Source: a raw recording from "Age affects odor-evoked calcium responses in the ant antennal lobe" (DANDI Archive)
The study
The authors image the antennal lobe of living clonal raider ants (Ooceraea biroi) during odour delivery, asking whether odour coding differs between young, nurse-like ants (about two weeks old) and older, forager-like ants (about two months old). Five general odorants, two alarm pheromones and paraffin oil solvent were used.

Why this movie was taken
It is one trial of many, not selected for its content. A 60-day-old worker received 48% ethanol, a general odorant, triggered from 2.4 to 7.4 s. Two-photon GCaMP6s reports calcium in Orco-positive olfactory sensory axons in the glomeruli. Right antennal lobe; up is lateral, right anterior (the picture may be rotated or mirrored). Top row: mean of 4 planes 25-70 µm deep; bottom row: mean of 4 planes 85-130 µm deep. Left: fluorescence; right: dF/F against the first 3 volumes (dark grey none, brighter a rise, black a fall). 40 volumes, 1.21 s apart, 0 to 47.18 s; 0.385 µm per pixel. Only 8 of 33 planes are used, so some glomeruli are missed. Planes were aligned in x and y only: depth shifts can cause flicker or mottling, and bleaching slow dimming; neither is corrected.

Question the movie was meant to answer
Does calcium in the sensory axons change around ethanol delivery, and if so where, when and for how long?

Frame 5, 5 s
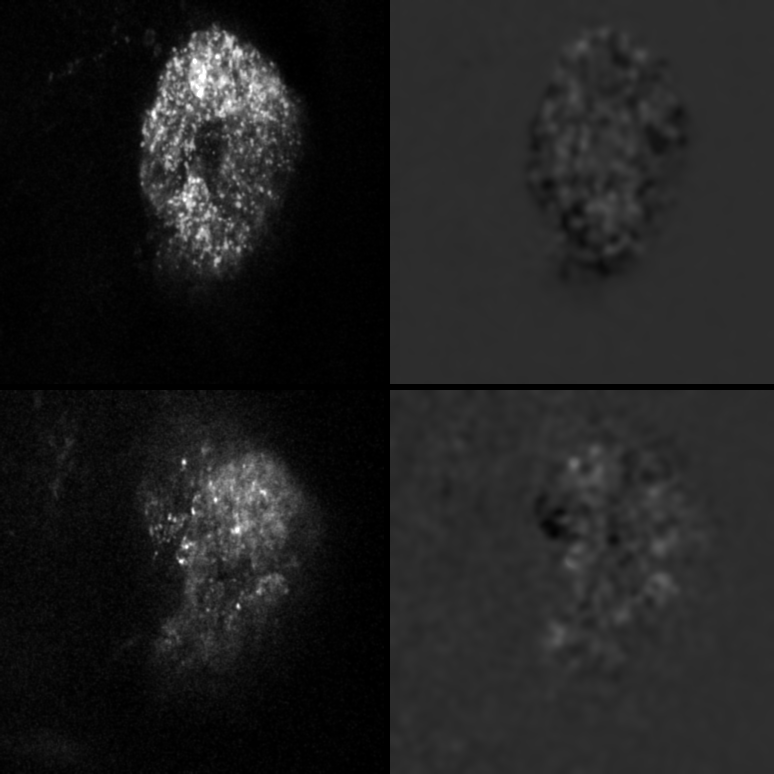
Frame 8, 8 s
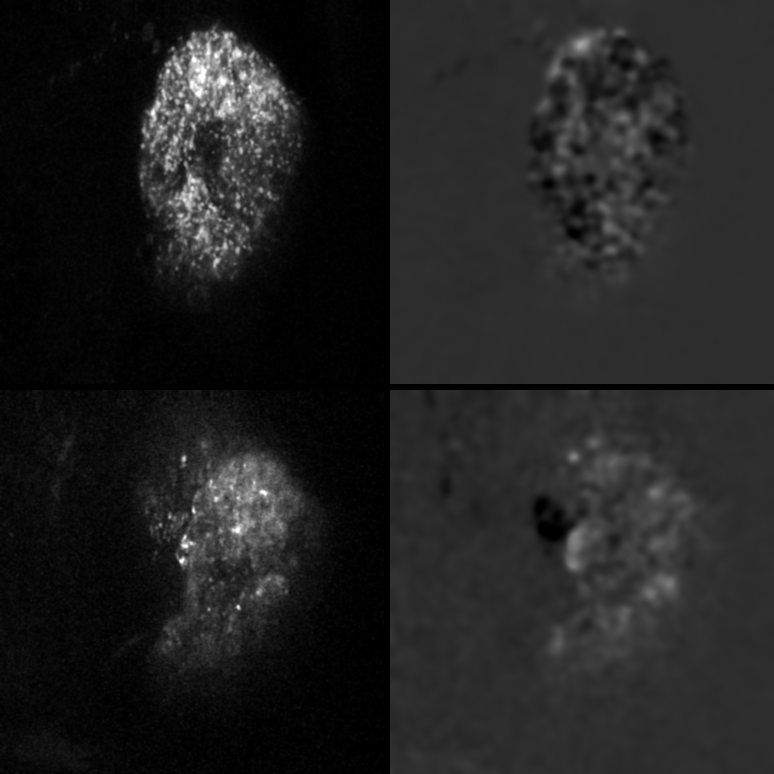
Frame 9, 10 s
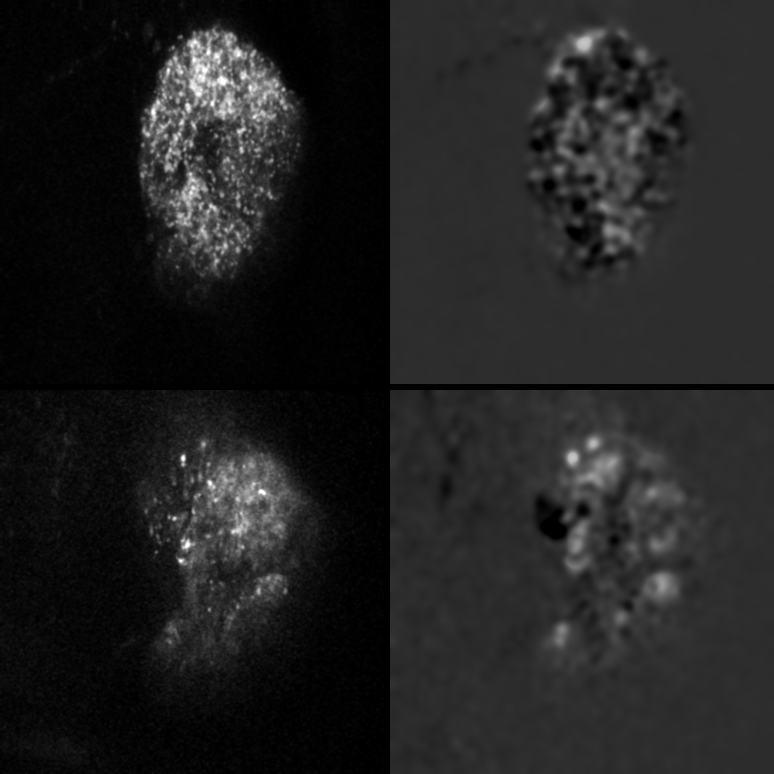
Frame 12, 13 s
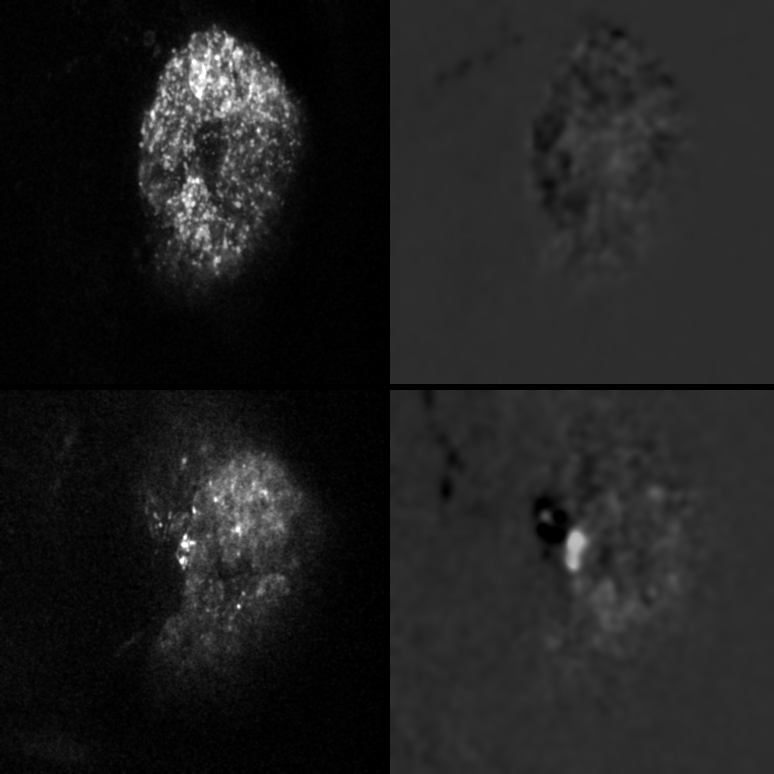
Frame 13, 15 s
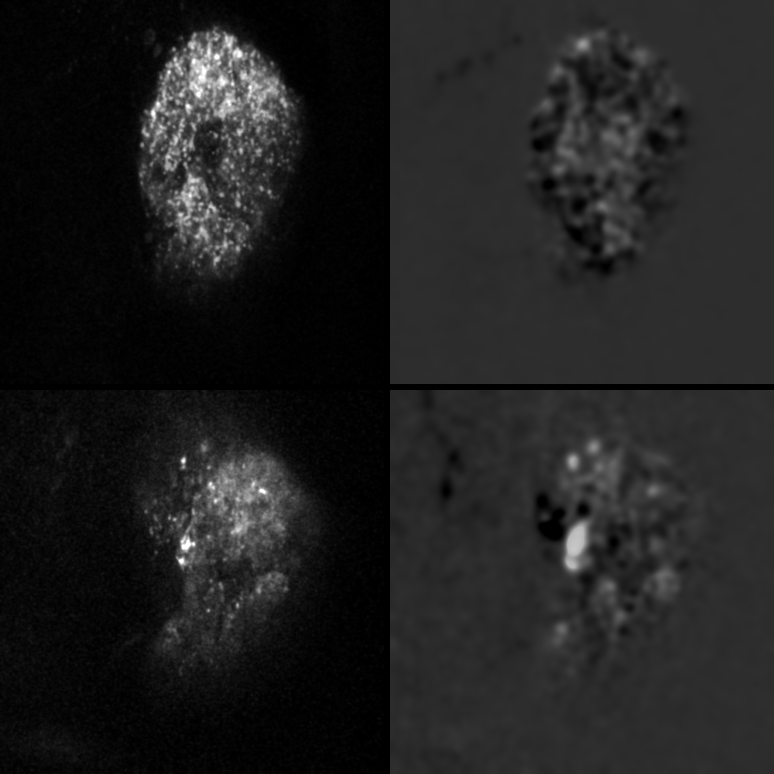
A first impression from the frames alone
Two axon puncta ramp for about 30 s after a 5 s odour trigger and do not follow the lobe's jumps. Seen in frames: a rise appears at the posterior edge around 4-6 s and grows to about 60% at 13 s, 100% at 18 s and 130% near 37 s. It dips modestly in between and is still slightly over 100% at 47 s. It persists while other deep patches come and go within single volumes, and the raw puncta stay in place and brighten. Established: GCaMP6s decays over seconds, so a brief odour response should not climb for half a minute. Inference: candidates are sustained calcium entry or failed clearance in a few axons (spontaneous, injured or light-stressed), a non-neuronal or autofluorescent body, or slow local tissue creep. The ant's other ethanol trial, per the notes, lacks a comparable rise, which argues against a repeatable odour response.

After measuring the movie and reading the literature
Bright axon spots double and stay bright
In one recording of one ant, a small cluster of spots where nerve fibres enter the smell centre became about twice as bright over half a minute and stayed bright, which may be calcium staying high in a few fibres but could also be slow local tissue movement.

What decides this case could not be tested: the full 33 planes, a calcium-independent label and a solvent trial were not available. What follows is one event in one of six movies.

At the posterior edge of the deep antennal lobe, beside the entering nerve, a compact group of pre-existing spots roughly doubles in brightness and stays bright to the end. The two spot groups average 2.1 times baseline in the second half, against 1.08 for the lobe box and 0.98 for the upper planes; clipping makes this a minimum. Four spots carry most of the rise, while two others barely change at first.

The brain moves in depth, but returns near its starting depth at 13.3 s. The lobe then matches the opening frames, yet the spot groups are 1.55-1.66 times brighter. In that frame 3 of 6 site maxima exceed 1.4-fold, against 0 of 13 in the nerve and 1 of 101 elsewhere. Matched early and late frames differ by 1.55-1.86, late ones by at most 1.23. The spot-to-lobe ratio reaches 2.28, against at most 1.44 in the ant's other two trials. Lobe-wide jumps therefore do not explain it.

Local creep might. The neighbouring nerve dims 20-25% and changes pattern for good; its early decline mirrors the spots' rise at r=-0.98; slow image drift tracks the spot trace. A nerve spot about 40 pixels away also steps up and stays up, and four unrelated spots do so in the isopropanol trial. Because planes are averaged and 15 um apart, a small tilt at the nerve entry could produce such a rise. Against creep, the same ant's other ethanol trial has similar nerve dimming without brightening, and here spots and nerve do not flicker together as they do in sibling trials.

The rise occurs in 0 of 5 other movies. It fails to recur with ethanol in the same ant and climbs for about 29 s after the trigger ends, so a reproducible ethanol response is unlikely.

I put sustained calcium in one or a few axons at about 55% and local creep at about 35%. That it is calcium is inferred; the cause is untested. The source paper measures glomeruli and does not mention such an event. The nearest result opened, prolonged calcium in fly sensory axons, is glomerular and reproducible. What remains is one unreplicated candidate, worth a check in the full volume.

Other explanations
1. Local depth creep at the nerve entry, bringing brighter stretches of the same axons into a sampled plane (about 35%, raised). For: nerve dims and decorrelates; onset mirrors the nerve (r=-0.98, frames 1-11); nerve spot (126,155) steps up persistently; persistent single-spot rises elsewhere in 2 of 6 movies, both from this ant; planes are 15 um apart. Against: several spots keep place and shape; rise continues at 12-18 s and 27-36 s while nerve brightness is roughly flat; matched lobe frames differ 1.55-1.86x, though matching the lobe does not fix the depth of the nerve. 
2. Reproducible ethanol response (about 4%). For: starts around the trigger. Against: absent in the ant's other ethanol trial and 2 of 2 other ants given ethanol; climbs about 29 s past the trigger end. 
3. Non-neuronal or autofluorescent body, or cell fragment (about 5%). For: compact and very bright. Against: pre-existing, seen in all 3 trials of the ant. 
4. Display, clipping, repeated frames, bleaching or gain (about 1%). Against: 40 distinct frames, flat lobe and top row; clipping only hides part of the rise.

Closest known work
Nearest opened: PMC5960692 (passages): fly ORN axons have 'prolonged' odour responses outlasting a 10 s odour. Same: sensory-axon calcium outlasting the stimulus. Differs: glomerular, reproducible, odour-specific. Left as new, if it is calcium: one isolated, unrepeated rise at the nerve edge of an ant lobe lasting to the end of the recording. 
PMC3226658 (opened, passages): a 5 s odour adds a delayed store-dependent calcium component in fly ORN terminals; differs in being repeatable with adaptation. 
PMC6581506 (opened, passages): ORN terminal calcium sustained during 2 min of odour; stimulus is present throughout. 
PMC3264548 (opened, passages): laser injury raises GCaMP about 200% within 2 s in a fly sensory neuron, back to baseline within 15 s; deliberate and faster. 
PMC11265976 (opened): slower decline in PGb to 3-hexanone; glomerular. 
PMC13733831 (opened, abstract only): spontaneous activity in developing ant OSNs; different stage. 
PMC4437044, PMC7614209 (not opened, listing only): calcium influx in damaged axons.

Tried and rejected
Global depth jumps as sole cause: rejected by matched frames. Transfer of light from the dimming nerve: about 56,000 units lost there against at least 388,000 gained; does not exclude exchange with unsampled planes. Search for a glomerulus rising with the spots: the partial-correlation map was unreliable under drift. Carry-over: isopropanol trial starts bright and fades, but its lobe fades too and order is unknown. Image components as a drift model: they absorb any slow signal, so R2 of 0.70-0.90 is not decisive either way. Uniqueness at single-spot level: rejected, persistent rises also occur at 3 other spots here and 4 in the isopropanol trial. First script failed on a missing module.

